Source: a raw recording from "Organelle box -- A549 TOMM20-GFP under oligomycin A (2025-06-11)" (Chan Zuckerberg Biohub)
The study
Live, uninfected A549 human lung adenocarcinoma cells, with endogenous TOMM20 tagged with GFP, were given oligomycin A (0.5 or 5 µM), which blocks mitochondrial ATP synthase, or the vehicle DMSO. Filming began about 3 h or 21 h after treatment; each of the six conditions has one well with nine fields.

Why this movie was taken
It is one field of well 02, given 0.5 µM oligomycin A 21 h before the first frame, in a collection comparing dose and treatment time against vehicle. It was not chosen for what it shows. Top left: TOMM20-GFP (mitochondrial outer membrane). Top right: brightfield, one plane. Bottom left: nuclear stain. Bottom right: merge, GFP green and nuclear stain magenta. Spinning-disk confocal; three frames, at 21, 22 and 23 h after treatment; 0.349 µm per pixel in the full-size movie. GFP is a maximum projection that may not span the cells' whole depth. Fluorescence is reduced in size, with gamma 0.7 and fixed contrast; the brightest parts can saturate. Bleaching, drift and focus are uncorrected. Cells can move, divide or detach unseen between frames. There is no pre-treatment frame, and fields of one well are not independent replicates.

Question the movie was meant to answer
What do the mitochondria, nuclei and cells look like at this dose and time, and does anything change across the three frames?

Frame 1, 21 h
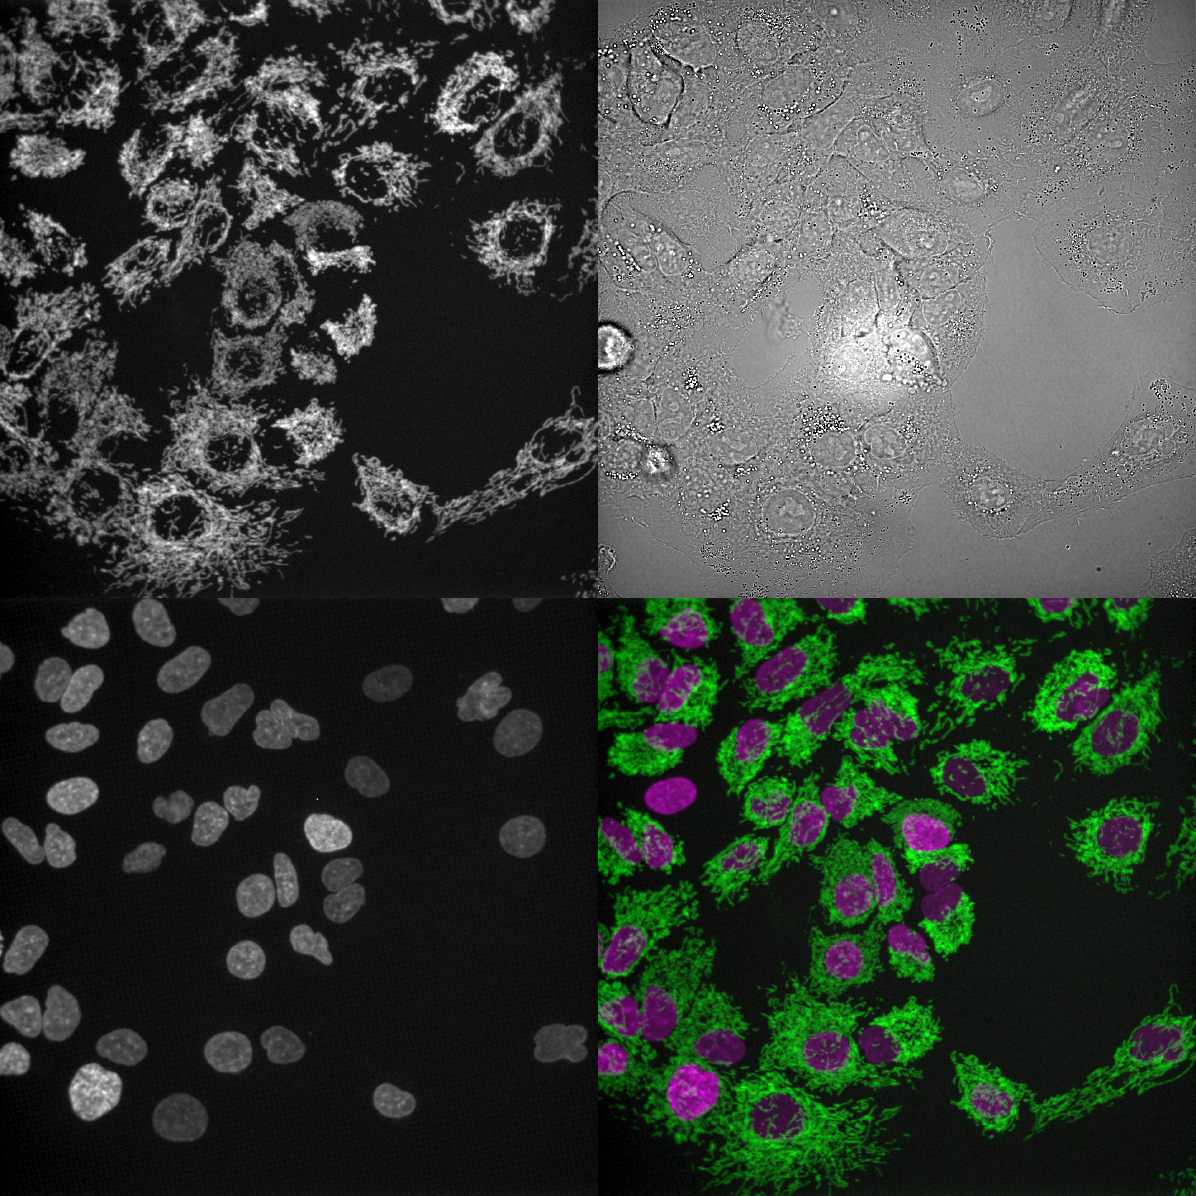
These A549 cells carry mitochondria that normally fuse, divide and travel along microtubules. The inner membrane pumps protons outward, and ATP synthase lets them back in to make ATP. Oligomycin blocks that return path, so mitochondrial ATP production stops and respiration slows. In other work, cultured tumour cells often survive this by glycolysis, while oligomycin can activate OMA1, which cleaves OPA1, limits inner-membrane fusion and fragments the network (PMC8027119). TOMM20-GFP tests that outcome through outer-membrane shape, but reports neither ATP nor membrane potential.

After 21 h at 0.5 µM, most cells remain attached and spread, with intact nuclei, so the drug has not caused wholesale death here. Many still hold threadlike mitochondria around the nucleus; the broad lower cell and the stretched cell at the gap extend long filaments outward. Others pack theirs into short, dense perinuclear clumps, so the population is mixed. One bright nucleus near the left edge has almost no TOMM20 signal around it, perhaps from low expression or focal depth.

Several nuclei are lobed or indented, and two cells at the left are rounded. The upper one, cut by the field edge, shows a strip of dense chromatin matching a plate-like core in brightfield, so it is probably in mitosis; the lower one has no nuclear stain and may be debris. Granules crowd many cell bodies, possibly lipid droplets or lysosomes. Vehicle cells at this time also mix long threads with perinuclear clumps, so this starting state cannot be assigned to oligomycin.

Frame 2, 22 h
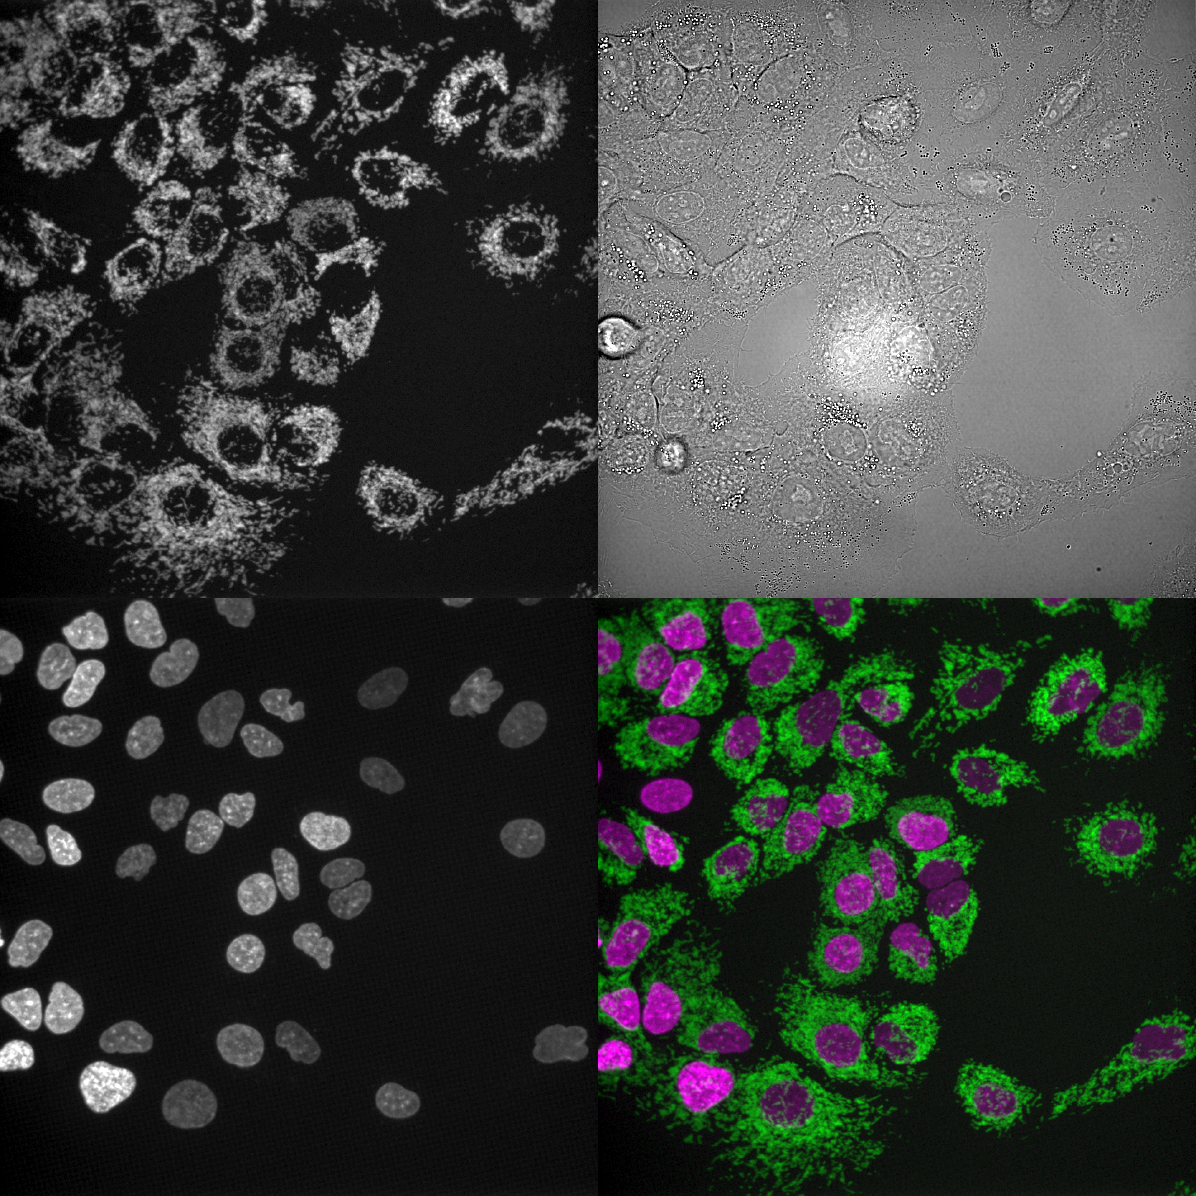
The mitochondrial network has probably shifted toward fission over this hour. In the broad lower cell and the stretched cell at the gap, long TOMM20 filaments give way to shorter rods and dots, and many neighbours change similarly. In the stretched cell, unbranched stretches shorten from about 5 to 3.3 µm. Some threads persist. Defocus is an unlikely cause, because fine detail in the TOMM20 and nuclear signals is undiminished. DRP1-driven division with OMA1-limited fusion would fit, but vehicle cells filmed the same way also lose peripheral threads, less sharply by this hour, so imaging or environmental stress is a strong alternative.

Some cells begin to draw in. The cell left of the gap loses its pointed extension and becomes more compact, and mitochondria withdraw slightly from the tail of the stretched cell. In the upper middle, two overlapping nuclei separate, one still lobed; the cell with the lobed nucleus now stands taller and contracted in brightfield.

The two rounded cells at the left are still round, with no division seen. The upper one keeps dense chromatin, and metaphase cells elsewhere in this well also stay undivided over this hour, so a stalled mitosis is plausible. Most nuclei stain brighter, by about a fifth at the median, without shrinking, probably from continued dye loading; no interphase nucleus visibly fragments.

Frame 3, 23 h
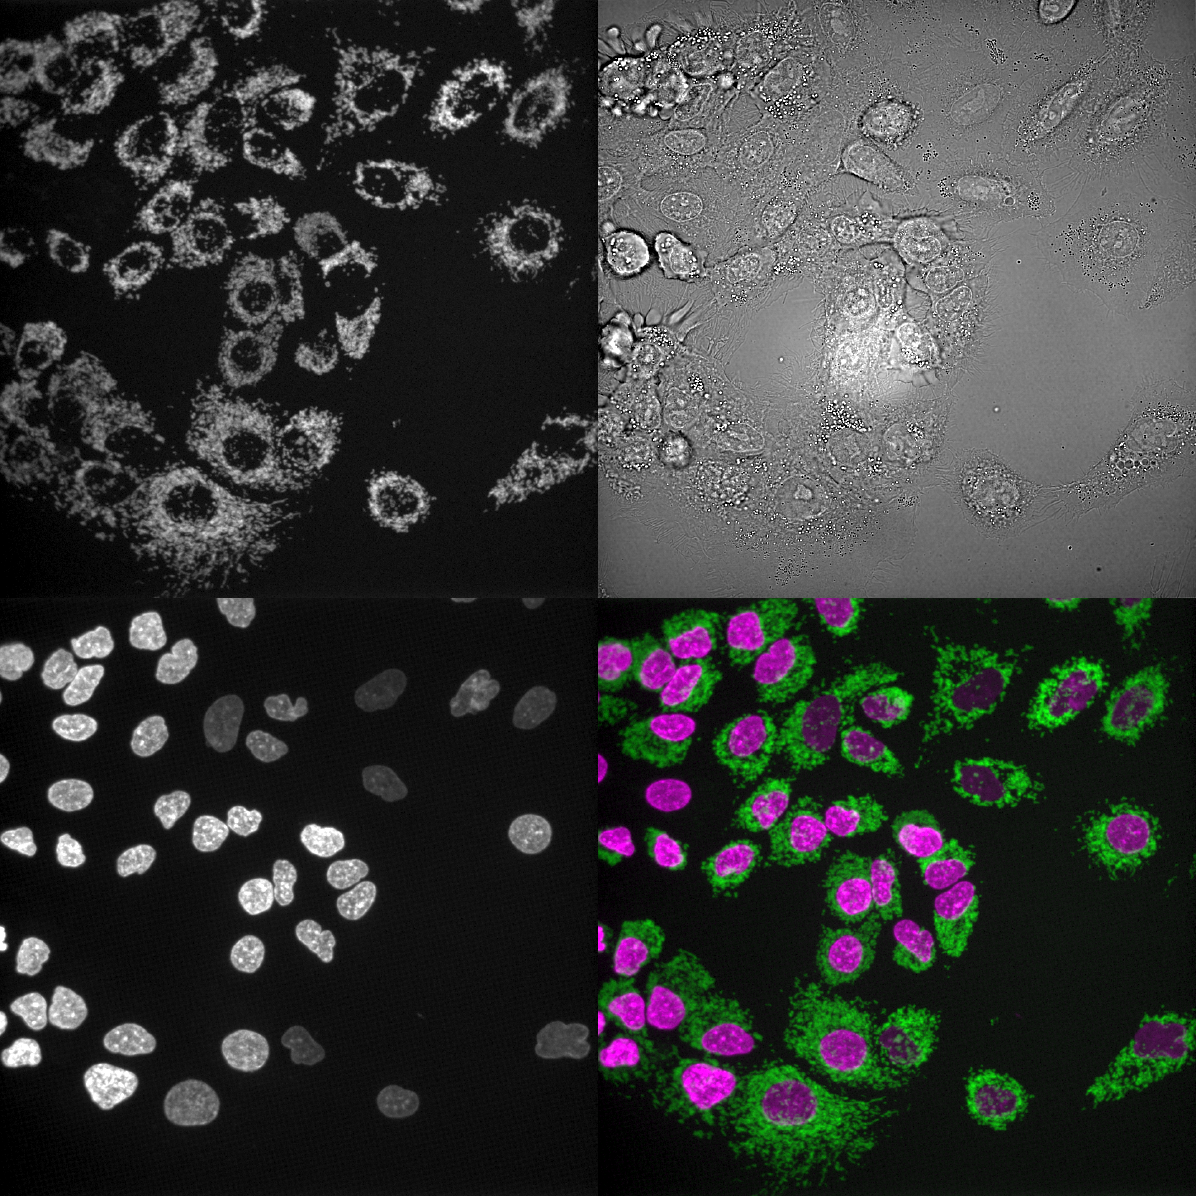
Many cells are now retracting and rounding, the largest change so far. At the left edge and upper left, flat cells pull in to compact, refractile bodies with bulging blebs, and fine strands splay from margins across the field, probably retraction fibres. TOMM20-labelled mitochondria crowd around smaller nuclei there, so their denser look need not mean more fission. Actomyosin contraction with weakening adhesion would fit, suggesting these cells still had some ATP. Vehicle cells in a field of the 3 h series also round and bleb by their third frame, so this is not specific to oligomycin; cumulative light or environmental stress is a leading candidate. Early apoptosis is possible, but no interphase nucleus visibly fragments.

The response is uneven. Several spaced cells toward the upper right narrow, with mostly short mitochondria, but stay attached and do not bleb. The stretched cell by the gap withdraws its mitochondria-filled tail from about 52 to 36 µm, measured from the nucleus, and a row of clear vacuoles beside its nucleus becomes more prominent.

Nuclei brighten sharply in many cells, to a median about 2.2 times the 21 h level, yet stay dim in others, so uniform dye loading is not enough. Nuclear area falls only about a tenth while total stain roughly doubles, so shrinkage alone cannot explain it; altered permeability or reduced ATP-driven dye export could. The upper rounded cell now blebs around a dense, knobby chromatin mass, consistent with stalled mitosis or dying; the lower one still shows no nuclear stain, making mitosis unlikely there.

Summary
A549 mitochondria continually fuse, divide and move. Oligomycin blocks ATP synthase, so these cells probably relied on glycolysis for ATP, though neither ATP nor respiration was measured. At 21 h most cells were spread, with intact nuclei; many kept long TOMM20-labelled threads, while others had dense perinuclear clumps. By 22 h rods and dots largely replaced those threads, even in cells still spread. Excess fission or limited fusion fits, and loss of focus is unlikely.

By 23 h many cells had retracted, most strongly at the left edge and upper left, where bodies became refractile and blebbed. Spaced cells toward the upper right narrowed but stayed attached, and most of their mitochondria were short. Retraction had begun in a few cells by 22 h. Nuclei brightened unevenly, to a median of about 2.2 times by 23 h, while their area fell only about a tenth. No interphase nucleus visibly fragmented and no division was completed; one rounded cell at the left edge held dense, plate-like chromatin throughout, so it was probably stalled in mitosis or dying. A stress response is better supported than completed apoptosis.

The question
The movie answers the question partly. It describes this field well: at 21 h, attached cells with mixed but often threadlike mitochondria and intact, sometimes lobed nuclei. It also shows clear change, with shorter mitochondria at 22 h and cell retraction with uneven nuclear brightening at 23 h. It cannot attribute either the starting state or the change to oligomycin. Two vehicle fields of the 21 h series also begin mixed, and their mitochondria shorten and some nuclei brighten, though with little rounding; a vehicle field of the 3 h series rounds and blebs by its third frame. Imaging or environmental stress shared by all wells is therefore a leading explanation. The drug may sensitise cells: retraction and brightening were stronger in the three 21 h oligomycin fields compared (two at 0.5 µM, one at 5 µM) than in those two 21 h vehicle fields, but the vehicle fields were sparser. Hourly frames cannot separate steady decline from a sudden event, and one field cannot represent the dose.

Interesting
1. Mitochondria shorten before most cells strongly retract (22 h, then 23 h). Fragmentation may precede contraction or share its trigger. In fibroblasts, blocking ATP synthase can itself induce fragmentation (PMC11089353), but vehicle mitochondria shorten here too. The order is fairly clear, causation unknown. Film faster in z-stacks, compare density-matched vehicle and unexposed fields, then reduce DRP1 or OMA1 and inhibit ROCK.

2. Nuclear stain rises cell by cell: a touching pair near the centre brightens over threefold by 23 h, while one of two neighbours in the lower middle stays dim. Uneven dye export or permeability could explain this; A549 cells have functional ABCG2, which exports Hoechst 33342 (PMC4633241), a candidate if the dye is of that type. A few vehicle nuclei also brighten about threefold, so the drug is not required. The difference is clear, the mechanism a guess. Block ABCG2, measure ATP, add an impermeant dye, and quantify DNA after fixation.

3. One nucleus near the left edge lacks surrounding TOMM20-GFP in all three frames, although brightfield at 23 h shows a flat cell there. Persistence favours lost or silenced tagging over transient defocus, with moderate confidence; a vehicle field also contains cells with very faint TOMM20-GFP, so expression varies without drug. TOMM20 antibody, a second mitochondrial marker and genotyping would distinguish tag loss from mitochondrial loss.

